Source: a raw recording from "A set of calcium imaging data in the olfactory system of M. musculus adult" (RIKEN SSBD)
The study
In vivo two-photon GCaMP imaging of the adult mouse olfactory system (sensory neurons, their axon terminals in glomeruli, and mitral/tufted cells), comparing activity during different kinds of nasal airflow and during odors at several dilutions.

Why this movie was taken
It is one of many recordings in that comparison; a matching one uses continuous airflow. Here, mitral/tufted cells (dendrites in glomeruli, inferred) are filmed with valeraldehyde 1:10000 and periodic airflow, one artificial sniff per 0.6 s; odor, dilution and airflow are inferred from labels, airflow also from the series' signals. GCaMP variant and genotype are not recorded. Both panels show the same 509 x 24 µm strip, 0.66 µm per pixel. Top: gray fluorescence, lightly smoothed. Bottom: dF/F against the mean of 41-46 s, 4 µm blur: black no change, red +30%, yellow +80%, white +150% or more, blue -25%, cyan -50%. There are 188 frames, 0.106 s apart, each the mean of 3 scans, covering 41.0-60.8 s of a 315 s recording. Stimulus times are not recorded; the first of six odor presentations is inferred at about 48 s. No motion or bleaching correction; focus shifts or movement could mimic signal changes.

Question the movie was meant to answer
Does mitral/tufted fluorescence change with the odor or with the sniff cycle under periodic airflow, and if so where and when?

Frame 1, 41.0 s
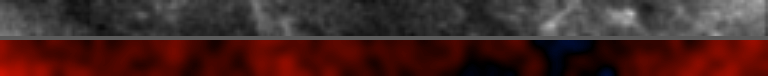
Mitral and tufted cells are the output neurons of the olfactory bulb, and each sends an apical dendrite into a single glomerulus, where its tuft receives glutamate from sensory axons that share one odorant receptor. Periglomerular and other local interneurons inhibit and time that output. Airflow matters because it delivers odorant in pulses and, in other work, can itself excite mechanosensitive sensory neurons, so mitral/tufted activity can follow the sniff even in clean air. GCaMP reports the resulting calcium, which lags and smooths the spiking. The experiment asks whether dilute valeraldehyde adds to, suppresses or reshapes any rhythm imposed by a sniff every 0.6 s.

The cells are now in their pre-odor state, about 7 s before the inferred onset. Resting fluorescence picks out a few brighter patches and a slanting process, probably dendrites, against diffuse neuropil; the strip is too narrow to outline whole glomeruli. Calcium signal across most of the strip sits modestly above its 41-46 s mean, roughly 5-18%, while the area around the slanting process is near or slightly below it. Such a broad elevation could be the active phase of a sniff shared by many glomeruli, spontaneous activity, or a small focus shift; one frame cannot separate these.

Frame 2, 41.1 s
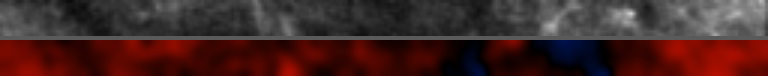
The mitral/tufted tufts remain in the same pre-odor state: most of the strip still holds calcium signal about 5-20% above its baseline mean. Persisting over two frames makes this elevation less likely to be single-frame noise, but 0.1 s is only about a sixth of a sniff cycle, so it cannot yet be called a sniff phase.

The differences between regions are small. The neuropil beyond the bright patches, on the side away from the slanting process, rises slightly, while the area around that process dips a little further below baseline and a second small dip appears nearby. Glomeruli driven at different sniff phases, or local inhibition, could produce such a split. However, these changes are about as large as frame-to-frame flicker, and a slight tissue shift beside a bright dendrite would also lower its dF/F, so I would not count them as a response. A return at 0.6 s intervals would be the evidence for sniff coupling.

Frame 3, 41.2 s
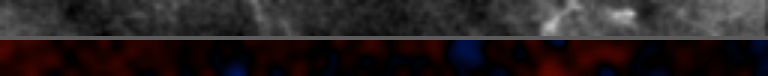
The broad pre-odor elevation across the mitral/tufted tufts and neuropil ends within one frame. Most of the strip drops from roughly 8-17% above baseline to near zero, most clearly in the neuropil beyond the bright patches. The slanting process does the opposite, going from slightly below baseline to slightly above it and standing out more crisply in the resting fluorescence.

Zero here is the average of the 41-46 s period and not absence of calcium, so the tufts have fallen back only to their mean level. A shared sniff-locked drive switching off could lower calcium in many glomeruli together, and a step of about 15% in 0.1 s is quick but possible for a fast GCaMP; the variant is not recorded. Because the process sharpens and changes in the opposite direction, a small focus shift, perhaps from breathing or pulse, may contribute. That also weakens local inhibition as an explanation for the earlier dip there.

The interval therefore shows a fast, field-wide fluctuation before the inferred odor onset. Whether it follows the airflow depends on its return about 0.6 s later.

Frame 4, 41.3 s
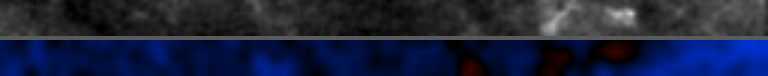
The diffuse signal from mitral/tufted dendrites and neuropil keeps falling and is now below its pre-odor mean along almost the whole strip. It sits about 5-10% down over most of it and about 15% down in the neuropil beyond the bright patches, so the drop at 41.2 s was one stage of a longer fall, not a return to rest. The slanting process gives back its small rise and sits close to baseline.

Because the reference averages several sniffs, a sniff-driven rhythm should swing below it between sniffs; a negative value therefore need not mean active inhibition. A shared lull in sensory drive fits the breadth. The swing over 0.2 s is about 15-20% in most of the strip and about 30% in the far neuropil, which is fast for slower GCaMP variants.

The bright patches stay near baseline, with part slightly above it, and a spot that dipped at 41.2 s now rises. Those tufts may keep a different phase, but a focus shift that dims neuropil while keeping them in plane would look similar. Recurrence at 0.6 s intervals is still the test.

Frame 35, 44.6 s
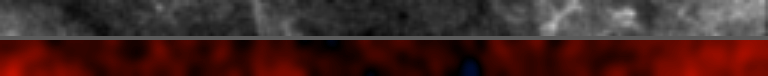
The mitral/tufted tufts and neuropil are still in their pre-odor state, cycling between low and high signal with no lasting shift. Since the 41.3 s low the far neuropil has peaked at about 41.6, 42.3, 42.9, 43.4, 44.1 and 44.6 s, one peak per 0.6 s, so the rhythm matches the artificial sniff. In the latest cycle the strip rises from about 5-20% below the mean at 44.4 s to about 5-20% above it within 0.2 s, much like the first frame. The far neuropil swings most, and a faint process near mid-strip stands out more clearly.

Regular recurrence fits a shared rhythmic input, such as sensory axons driven by each pulse of airflow, by odorless mechanical stimulation or by traces of odorant. Its period alone cannot exclude airflow-locked movement of the tissue. The slanting process and bright patches hold their lateral position from cycle to cycle, so any such movement would have to be mostly in depth.

Part of the small spot that was raised after the 41.3 s low is now slightly below baseline, through local inhibition, a focus shift or noise. The bright patches also dimmed in the 44.4 s low, which weakens my suggestion that they keep a separate phase.

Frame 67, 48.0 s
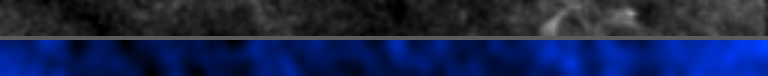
The mitral/tufted tufts around the slanting process have had an episode of activity of their own before any odor was expected. From about 45.7 s their calcium rose to about 20% above baseline (about 35% along the process) and stayed raised for roughly two sniffs while the neighbours fell 10-20% below baseline at 46.1-46.2 s. It was back near baseline by 46.7 s, then exceeded its surroundings again more weakly near 47.0 and 47.6 s. Its sharp edges, about 30-50 µm apart, and steady lateral position suggest activity of one group of dendrites, probably spontaneous bursting or stronger input to one glomerulus, though local movement in depth is possible.

Elsewhere the pre-odor rhythm continues. The signal was about 5-20% above baseline over most of the strip at 47.7 s, then fell over 0.3 s to about 5-20% below, lowest in the far neuropil. This resembles the 44.4 s low, so although it coincides with the inferred odor onset, I would not call it odor-evoked suppression. Odor arrival, receptor transduction and synaptic relay also take time.

A shared lull between sniffs could produce the fall. However, the faint mid-strip process nearly disappears and the slanting process changes outline while staying in place, so a focus shift may contribute. The small spot near mid-strip falls with its surroundings in this low, so it does not consistently run opposite to them.

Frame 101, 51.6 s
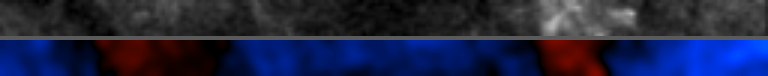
Odor has very probably driven a strong, local excitation of mitral/tufted tufts, now mostly over. At 48.5 s a broad domain about 90-120 µm wide, toward the end of the strip away from the far neuropil, began to rise while everything else was in its low. Within 0.2 s it passed the +150% top of the scale. A second domain about 100 µm wide, at mid-strip, and the strip end beyond the broad domain rose 40-60% at 48.7 and again, a little less, near 49.4 s. Between these crests the second domain fell almost to baseline, whereas the broad one stayed above 120%, as expected if calcium cannot clear between sniffs. Both fell after 49.5 s; the broad domain was down to about 15% by 50.4 s but still gains about 20% per sniff.

These sizes fit one or a few glomeruli (median diameter about 78 µm, PMC12686850), presumably with receptors sensitive to valeraldehyde. Neighbouring dendrites stayed in place, which rules out a focus shift as the main cause.

The far neuropil did the opposite: its crests at 48.8 and 49.5 s stayed below baseline and its lows reached about 27% down, recovering by 50.0 s. Lateral inhibition or less sensory glutamate could cause that. The slanting-process domain was barely changed during the main response; its brief 20% rises near 49.8 and 51.4 s resemble its pre-odor episode, so I would not credit them to odor.

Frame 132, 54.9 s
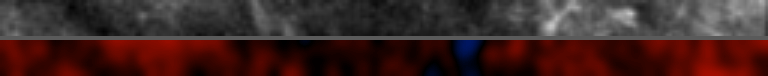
The odor response is fading out in the broad domain, and its mitral/tufted tufts are close to rejoining the shared rhythm. Extra calcium still rode on each sniff after 51.6 s, with peaks of about 20% at 51.9, 52.4 and 53.1 s, falling to about 14% at 53.7 s and about 10% at 54.2-54.9 s, near its neighbours. In the 54.6 s low the domain falls slightly below baseline, so little extra calcium remains. A tail of several seconds could come from lingering odorant, slow receptor shut-off or continued firing in the most strongly driven glomerulus; without stimulus times they cannot be separated.

The domain around the slanting process, raised at 51.6 s, sits about 13% below baseline with its surroundings in the 54.6 s low. Its bright dendrites stay in place, which supports calcium clearing over a lateral shift, and its rise ended earlier than the broad domain's tail, as expected for a separate episode.

The rhythm itself persists: most of the strip rises in 0.3 s to about 5-18% above baseline, resembling pre-odor peaks. The broad domain's end of the strip rises about one frame before the slanting-process domain in this cycle, perhaps reflecting different sniff phases. The small mid-strip spot changes little between low and peak.

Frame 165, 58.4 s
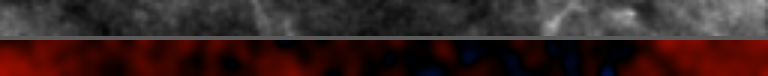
The mitral/tufted tufts are back in the shared rhythm without visible odor-linked excitation. The broad domain, whose odor tail was nearly gone at 54.9 s, peaks at only about 3-8% through the interval and falls about 10% below baseline in the 58.1 s low with its neighbours, so its odor signal has cleared.

The domain around the slanting process now runs lower than the rest. It sinks about 20% below baseline in that low, is still about 10% down one frame later while much of the strip nears baseline, and only regains baseline when both ends are about 12% above it. It rises in the same frames as they do, so this is a lowered level more than a later sniff phase. Lower activity of these dendrites or slow focus drift could do this; because the domain also rose and fell on its own before the odor, the odor need not be the cause.

The far neuropil rises about 35% in 0.2 s, as in ordinary cycles. A faint bright structure appears at the small mid-strip spot during the low and fades at the rise, favouring slight movement through focus over local inhibition.

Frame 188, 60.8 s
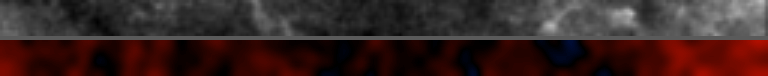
The mitral/tufted tufts end the movie in the shared rhythm, with no odor-linked excitation left. In the 60.5 s low the broad domain falls about 8% and the slanting-process domain about 13% below baseline with their neighbours, so the large calcium rise that began at 48.5 s was transient.

The slanting-process domain stayed about 20% down near 59.3-59.4 s, one frame into the recovery of the rest of the strip, but rose to about 4% by 59.6 s and recovers with most of the strip by 60.7 s. Its low level is therefore variable and not a lasting loss of response. Only a small patch beside the process stays slightly below baseline at 60.8 s, much as in the first, pre-odor frame.

The broad domain's end rises first in this cycle. The far neuropil is still about 16% down at 60.6 s, then climbs to about 15% above baseline in 0.2 s, so glomeruli may receive sniff input at slightly different phases. A faint structure again marks the mid-strip spot in the low, so slight movement may contribute there.

Overall, the movie shows a sniff-locked rhythm before and after a strong, local and brief excitation that odor very probably caused; repeated presentations would have to confirm it.

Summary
Mitral and tufted cells relay the input each glomerulus receives from sensory axons, under local inhibition; their GCaMP signal is a delayed readout of that activity. Before the odor, tufts and neuropil cycled together every 0.6 s, matching the airflow, about 5-20% above to 5-20% below the mean. At 48.5 s a broad domain 90-120 µm wide began to rise and within 0.2 s passed the +150% top of the scale. A second domain at mid-strip and the strip end beyond the broad one rose 40-60% in two crests near 48.7 and 49.4 s. The far neuropil did the opposite: its rhythm continued weakly, but around a level about 17% lower, until about 49.8 s. The broad domain fell to about 15% by 50.4 s and kept a small, sniff-coupled excess until about 54 s. The domain around the slanting process had brief episodes of its own, including one at 45.7-46.6 s, before odor.

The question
Yes for both. Fluorescence follows the sniff: the 0.6 s rhythm is present along most of the strip and is virtually absent in the matching continuous-airflow recording of the same strip. That ties it to airflow pulses; lateral movement is negligible, but small airflow-locked shifts in depth could still add to it. Fluorescence also changes with the odor: strong excitation of two domains and the adjoining strip end from 48.5 to about 50 s, and suppression of the far neuropil from about 48.5 to 49.8 s. The same domains respond in the continuous-airflow recording from about 49.1 s, so odor is very probably the cause, although stimulus times are not recorded and only one presentation is shown for each airflow. The rises around the slanting process cannot be assigned to odor, since similar ones occur before it and under continuous airflow.

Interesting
1. Two domains follow the odor differently. The mid-strip domain falls nearly to baseline between crests, while the broad one stays above 120% and keeps a tail of about 4 s. Stronger receptor drive with incomplete calcium clearance could explain this. Similar twin crests about 0.55 s apart appear under continuous airflow, so pulsed odor delivery may set them, and not the sniff alone. Test with recorded odor concentration and airflow, and a wider dF/F scale, because the broad peak is clipped.

2. The far neuropil is suppressed while other domains are excited. Lateral inhibition could do this, but in other work suppressed mitral/tufted calcium was nearly always matched by reduced glutamate input (PMC8059884). The drop is clear here and much weaker under continuous airflow; its cause is uncertain. Test by imaging glutamate and calcium together, with clean-air valve switches.

3. The slanting-process domain rises by about 20% at 45.7, 49.8 and 51.4 s, starting at varied sniff phases and staying up while neighbours fall. It also fluctuates under continuous airflow. Spontaneous bursting in one group of dendrites is likely, local movement in depth less so. Test with a calcium-independent red fluorophore and blocked sensory input.

